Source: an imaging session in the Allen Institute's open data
# One flash, two waves: response, pause and rebound in a column of mouse visual cortex

When a grating flashed in front of this mouse, its primary visual cortex answered twice. Cells fired while the grating was on, fell nearly silent after it vanished, and then fired again at a blank screen. On repeated flashes the second wave was as tall as the first, and it identified the grating almost as well.

The first wave had a structure of its own. It began in a thin sheet of cells that responded within about 40 ms and hardly cared whether they had just seen the same grating. The farther above or below that sheet cells lay, the more they favoured a grating that had changed. Such a signal of change could tell the mouse when to lick for water, and the cortex kept producing it for half an hour after the mouse had stopped working.

## The circuit and the experiment

In the textbook account, signals from the eye pass through the thalamus and enter primary visual cortex mainly in layer 4. They spread upward to layers 2 and 3 and downward to layer 5, which also receives some thalamic input directly.

Here 3,316 cell bodies were imaged in one column of that cortex, 400 µm wide, in a female mouse five and a half months old. Eight planes, at nominal depths of 45 to 306 µm, were each sampled about 11 times a second. The calcium indicator, jGCaMP8s, was expressed in neurons of all classes and tethered to ribosomes to keep it in the cell body. Most of the cells are presumably excitatory, but their types are unknown. Isolated calcium transients fell by half in about 0.2 s, fast enough to separate events within one flash cycle.

The mouse was at an early stage of learning a change-detection task. For an hour, a stationary grating appeared for 250 ms, followed by 500 ms of grey. It repeated, typically about a dozen times, and then turned by 90 degrees. A prompt lick after the turn earned water, and an early lick postponed the turn. There were 4,799 flashes and 289 changes, with five minutes of grey screen before and after, and a natural movie at the end.

There were four gratings: two orientations, each in two versions rotated by 180 degrees. The cells treated these versions as opposite phases, with light and dark bars exchanged. The orientations are called vertical and horizontal here, following the usual display convention. "Activity" means firing inferred from the calcium signal, often as a multiple of its level during the long grey screens. All measurements come from this one session.

## The column pauses after each flash and then rebounds

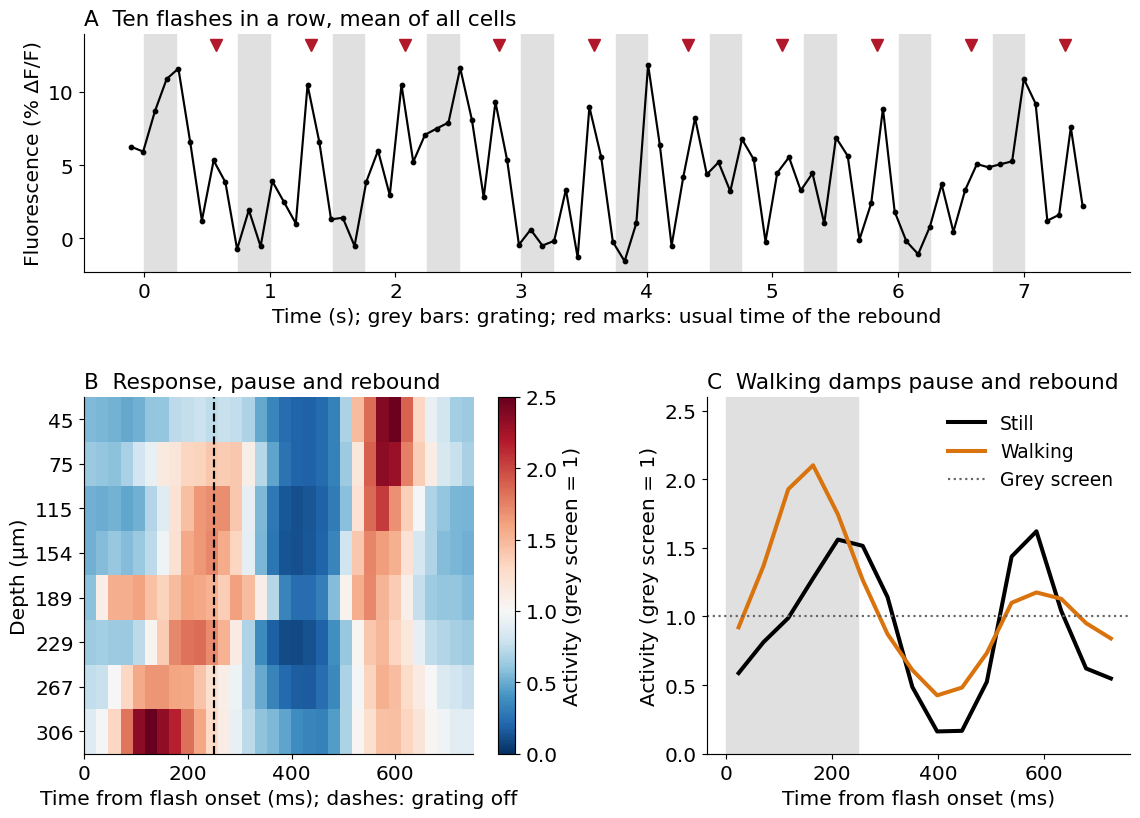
On repeated flashes, population activity peaked at 1.6 times the grey-screen level near the end of the grating. About 160 ms after the grating vanished, it had fallen to 0.17 of that level. It then rebounded to 1.65, peaking 575 ms after flash onset. Over the whole cycle it averaged 0.96. Taken over the hour, repeated flashes thus added no net activity to the column. They rearranged its firing in time.

The pause involved nearly every cell and nearly every flash (panel A). In it, 95% of cells dropped below their own grey-screen level, and the population fell below half that level on 94% of flashes. It arrived at all depths within about 50 ms. The rebound was top-heavy (panel B). At 75 µm it reached 2.4 times the grey level, against 1.4 for the response to the grating itself. At 306 µm the order was reversed, 1.5 against 2.6.

Inferred firing probably exaggerates the silence, but the pattern was also in the raw fluorescence, where 99% of cells brightened between pause and rebound. So did 88% after the surrounding glow was subtracted in full, although only 57% then dipped below their grey-screen level. Body movement did not create the pattern, which was strongest when the mouse sat still. Fluorescence then climbed by 5.3 percentage points from pause to rebound, against 1.3 on 90 flashes during slow walking. In inferred firing the effect was milder (panel C). Walking raised activity in the pause from 0.16 to 0.44 of the grey level, and weakened the rebound mainly in the upper planes.

Other work has found that visual stimuli can set off oscillations of about 3 to 5 Hz in mouse visual cortex, and that familiar stimuli do so reliably (Einstein et al., 2017; Gao et al., 2021). The pause and rebound may be one cycle of that rhythm, cut short by the next flash. A plausible mechanism is a wave of inhibition in cortex or thalamus, followed by firing on release. Because every flash lasted equally long, this session cannot show whether the onset or the offset starts the sequence.

## The rebound identifies the grating during the blank

The rebound was selective. Counting cells that distinguished the gratings and at least doubled their grey-screen activity for one of them, 44% responded during the flash and 31% during the rebound. Fourteen percent met this standard only in the rebound.

The population identified which of the four gratings had appeared on 96% of held-out flashes during the first wave, and on 94% during the rebound. Chance was 25%. This was not just lingering calcium from the first wave, which could only fade. In 88% of cells with a selective rebound, the extra fluorescence for their preferred grating grew between pause and rebound, and on average it nearly tripled. Nor was it a slow trace of many repetitions. After the very first flash of a new grating, the rebound named the new one 93% of the time.

The second wave was an imperfect copy of the first. Among cells active in both, 79% kept their preferred orientation, but only 45% kept the same grating, while 34% switched to its opposite phase. For a given grating, the size of the rebound was almost unrelated to the size of the response before it (rank correlation 0.06). It did predict the response to the next flash (0.41).

Funayama et al. (2015) described a late, orientation-selective reactivation after flashed gratings in mouse visual cortex, which enhanced responses to a matching stimulus. That response lasted about 2 s and was not evident after flashes longer than 200 ms, so the brief rebound here may be a different event. The grating's identity could be held through the pause by recently used synapses or by the few cells that keep firing. It could also arrive afresh from the retina or thalamus. The disappearance of a grating is itself an oriented stimulus, and the rebound may be a late response to it.

## A thin sheet of cells responds first

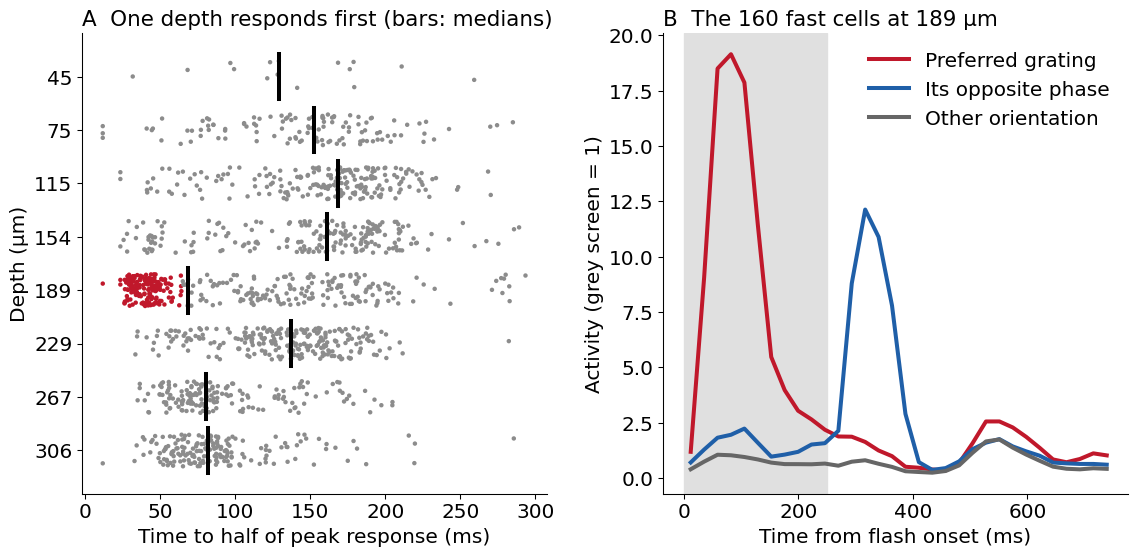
At 189 µm, 160 of 584 cells (27%) reached half their peak response within 65 ms, with a median of 41 ms. Cells this fast made up only 6% of the plane 35 µm above and 3% of the plane 40 µm below. The upper of those two neighbours was scanned at the same instant, so the difference is not an error of timing between planes. Absolute times are uncertain by about 20 ms.

The rest of the column did not simply follow in order of distance. On repeated flashes, responsive cells in the two deepest planes came next, at a median of 81 ms, and 11 to 13% of cells there also counted as fast. Cells at 229 µm, directly beneath the sheet, took 137 ms. Those at 75 to 154 µm took 162 ms.

The fast cells behaved like classical simple cells, whose receptive fields have separate regions for light and dark. They fired a brief burst when their preferred grating appeared. When the opposite phase appeared they stayed nearly quiet, and then fired when it vanished (panel B). This pattern held for 71% of the fast cells and only 7% of the slower responsive cells in the same plane. It makes sense because removing a dark bar brightens the same patch of retina as adding a light one. For a moment after each flash, this plane signalled a negative of the picture: on 91% of flashes its activity matched the opposite phase.

Speed and receptive-field behaviour both suggest that these are layer 4 cells driven directly by the thalamus. The anatomy is compatible but does not single out this plane. Cell bodies were small and densely packed from 115 to 229 µm, just under 11 µm across, and larger in the two deepest planes, about 12.7 µm, as expected of layer 5. Moreover, 189 µm is much shallower than layer 4 is usually placed. The nominal depths may be underestimates, or the cortex may be compressed under the window. The layer names remain an inference.

## The signal of change grows with distance from the fast sheet

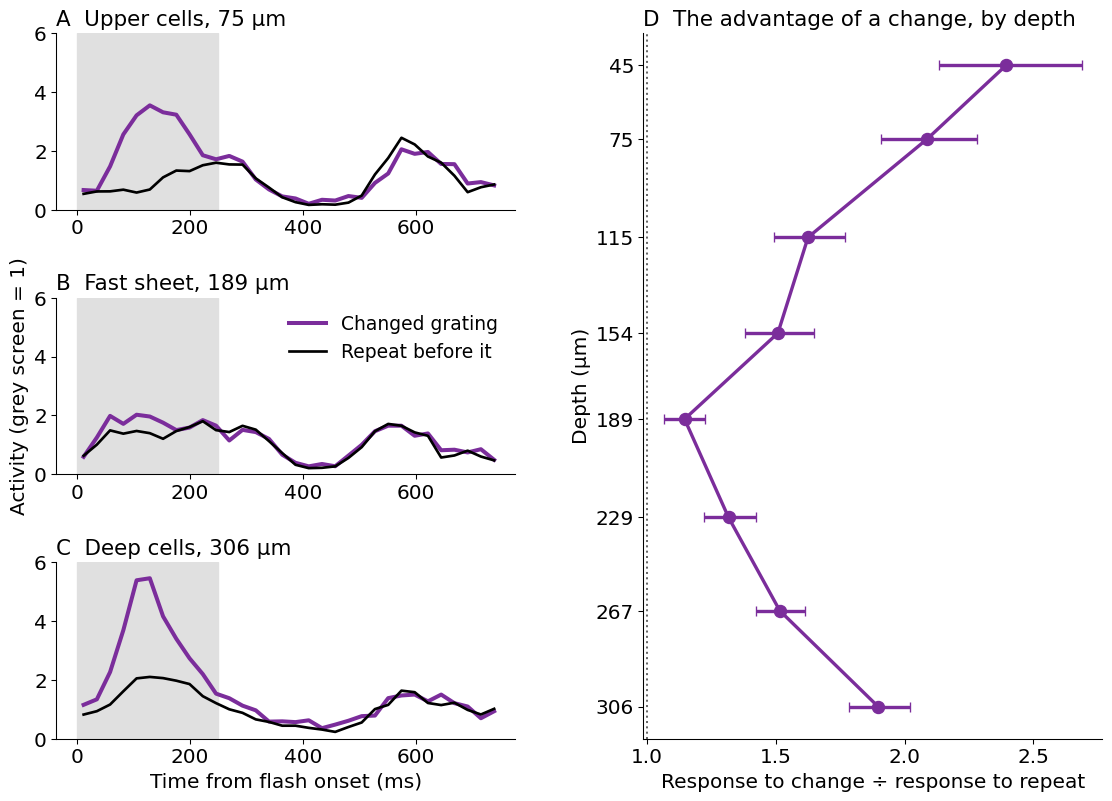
A changed grating evoked more activity than the repeat just before it, as is usual in this task. The size of that advantage traced a V through the column. The ratio was 1.15 at 189 µm (95% interval 1.07 to 1.22). It rose upward to 1.5 at 154 µm, 2.1 at 75 µm and 2.4 among the few cells at 45 µm. It also rose downward, to 1.9 at 306 µm.

The fast cells were almost immune to repetition. After a small dip on the second flash, they kept 92 to 96% of their response to a new grating, even when they had been picked using separate change flashes. Slower cells in the same plane kept 54 to 62%, deep cells about half, and upper cells 37 to 39%. One exposure was enough. At 75 µm the second flash evoked 44% as much activity as the first, and the eighth to tenth flashes evoked 45%.

Repetition mostly removed the early part of the response. Upper cells reached half their peak at 117 ms for a changed grating, 45 ms sooner than for a repeat. The rebound barely registered the difference, being only 6% larger after a change.

Licking and reward do not explain the V. It persisted on 151 changes when the mouse neither licked nor moved the wheel, with ratios of 2.1 at 75 µm, 1.07 at 189 µm and 1.8 at 306 µm. Sham changes, in which the grating stayed the same, gave 1.03 across the column.

If the fast sheet is the input stage, most of the sensitivity to change is made after the signal enters cortex. The simplest mechanism is that synapses leaving the fast cells weaken with use. A repeat would arrive over depleted synapses and bring its targets to threshold late, while a new orientation would use rested ones. Networks with such synaptic depression can perform a natural-image version of this task (Hu et al., 2021). Orientation-specific inhibition, or an active signal of surprise, could also produce these results.

## The mouse quits while the cortex keeps detecting

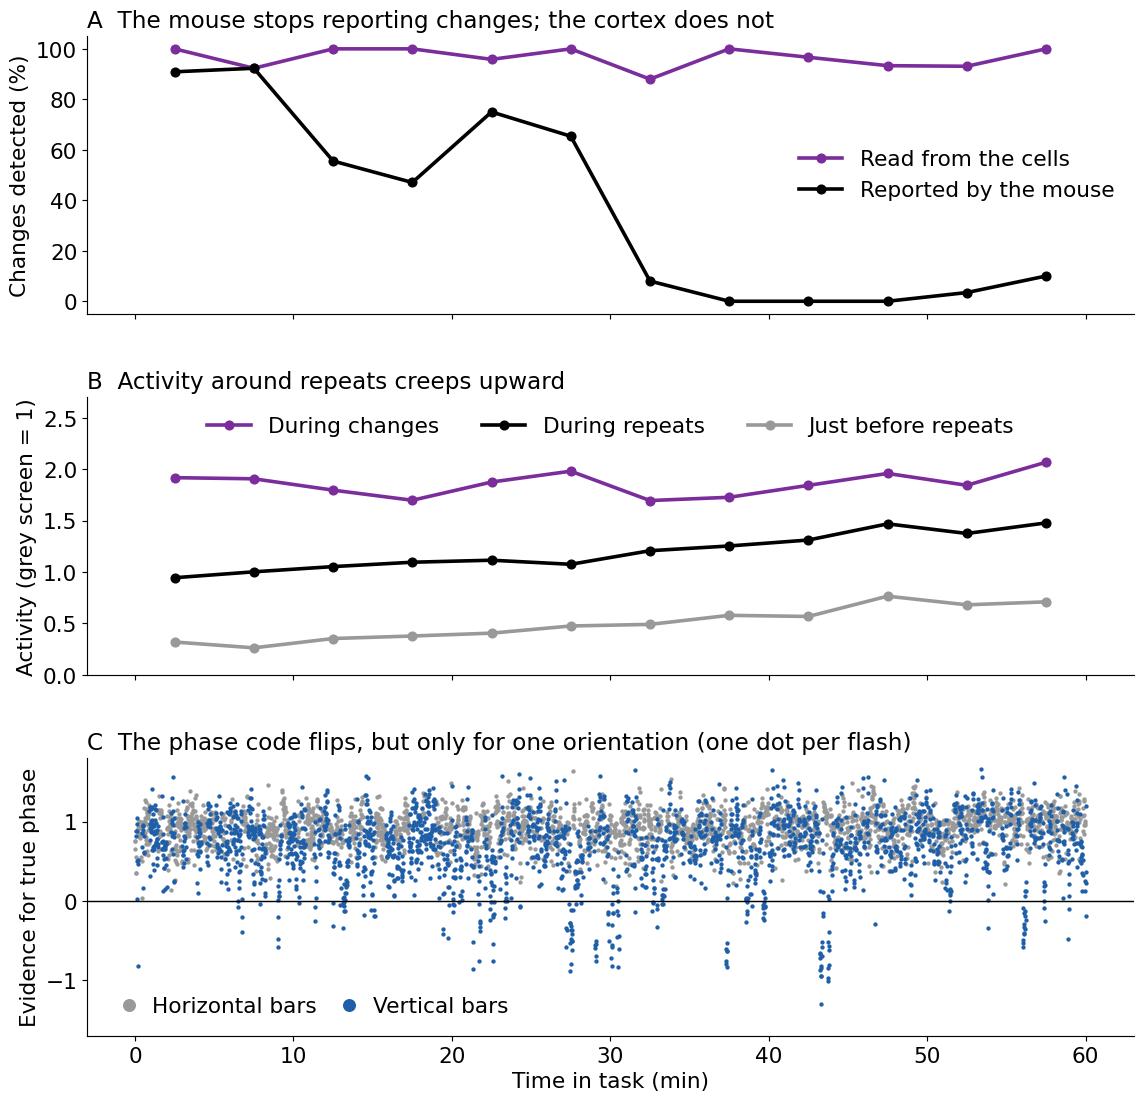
In the first half hour the mouse reported 75 of 109 changes (69%), typically licking after 430 ms. It licked at only 4 of 28 sham changes, although it cut short 177 of 320 trials by licking early. In the second half hour it reported 6 of 175 changes (3%).

The cells did not follow (panel A). Their activity in roughly the first 220 ms, well before the lick, flagged 99% of the changes that the mouse reported. It also flagged 97% of those missed in the first half and 95% of those missed in the second, while wrongly flagging 1% of the preceding repeats. Within the first half, the strength of this signal did not separate hits from misses (0.52, on a scale where 0.5 is chance). Hits did have 55% more activity at the time of the rebound, but by then the mouse was licking and receiving water. The misses therefore probably arose downstream, perhaps because the mouse was no longer thirsty.

Something did drift (panel B). Between the first and last ten minutes, activity during repeats rose from 0.97 to 1.42 times the grey level, with the mouse still and not licking. Activity during changes stayed near 1.9, so a change stood out less by the end. Most of the rise was already present just before each repeat, where activity climbed from 0.29 to 0.69. The pause stayed as deep as ever, and the rebound hardly changed. What faded was a second dip, between the rebound and the next flash. It filled in gradually, at every depth, and had begun to do so before the mouse quit.

The focal planes moved by no more than 1.5 µm. Average grey-screen activity was the same before and after the task, although it fell by about a fifth at 75 µm and rose by as much at 267 µm. One guess is that the inhibition that follows the rebound slackened over the hour. Declining arousal is not an obvious cause, because walking filled in the same dip, but no pupil measurement was available to test it.

## The phase code flips for only one orientation

During the flash, the population never mistook one orientation for the other in 4,799 presentations. It never mistook the phase of a horizontal grating either, in 2,417. Yet it signalled the wrong phase on 176 of 2,382 vertical flashes, or 7.4% (panel C above).

These errors were organised. After one flip, the next flash was also flipped 60% of the time, and the longest run lasted 15 flashes. When the upper planes flipped, the deep planes did too on 56% of occasions. Flips occurred on 6% of vertical flashes when the mouse was still and on 16 of 43 (37%) when it walked, though all 16 fell in three bouts of walking.

The likely cause is the eye. Head-fixed mice make saccades almost entirely along the horizontal axis (Zahler et al., 2021). A sideways shift of one bar's width exchanges light and dark for a vertical grating and leaves a horizontal grating unchanged. On this reading, the cells correctly reported what fell on the retina. Eye position was not available to confirm it. Either way, orientation, the feature that earned reward, was unaffected.

## Cells share little of their variability, even with neighbours and tuning partners

Activity was concentrated. On a typical repeated flash, the most active 5% of cells supplied 66% of it, and on the grey screen they supplied 76%. Cells that answered the gratings weakly were not blind, however. Of those that met the response standard in neither wave, 79% responded repeatably to the movie, close to the 81% of all cells. That share rose from 51% at 75 µm to 96% at 229 and 267 µm, although signal quality also differs with depth.

Orientation preferences formed no appreciable map. Responsive cells 15 to 60 µm apart in a plane shared an orientation 50.8% of the time, against 50.3% with positions shuffled. Shared fluctuations from flash to flash were weak and faded little with distance, from a correlation of 0.037 between close neighbours to 0.027 beyond 250 µm.

Tuning mattered about as much as distance. Across repeats of any one grating, cells with the same preference correlated at 0.048, against 0.031 for different orientations and 0.025 for opposite phases of one orientation. Part of that gap arose because tuning partners were driven at the same time, and busier cells correlated more. Equally active pairs that preferred different orientations reached 0.037.

The remaining advantage was larger for cells preferring vertical bars than horizontal ones (0.016 against 0.006), so sideways eye movements may supply some of it. Similarly tuned neurons are known to connect preferentially (Ding et al., 2025), which could also contribute. On the grey screen the advantage was small, at 0.022 for the same grating against 0.018 for different orientations. That favours shared visual input, or connections that matter mainly when the cells are driven.

## What this column suggests

This cortex offered two possible memories of the last flash. One was silent and showed up as a weaker, later response to a repeat, increasingly so with distance from the fast sheet. The other was active, a rebound that identified the grating in the middle of the blank, whether as a stored trace or as a late response to its disappearance. Both were present when the mouse had stopped working, so neither is sufficient for the behaviour. Varying the lengths of the flash and the blank, or silencing the cortex during the rebound alone, could show what starts the rebound and whether the animal uses it.

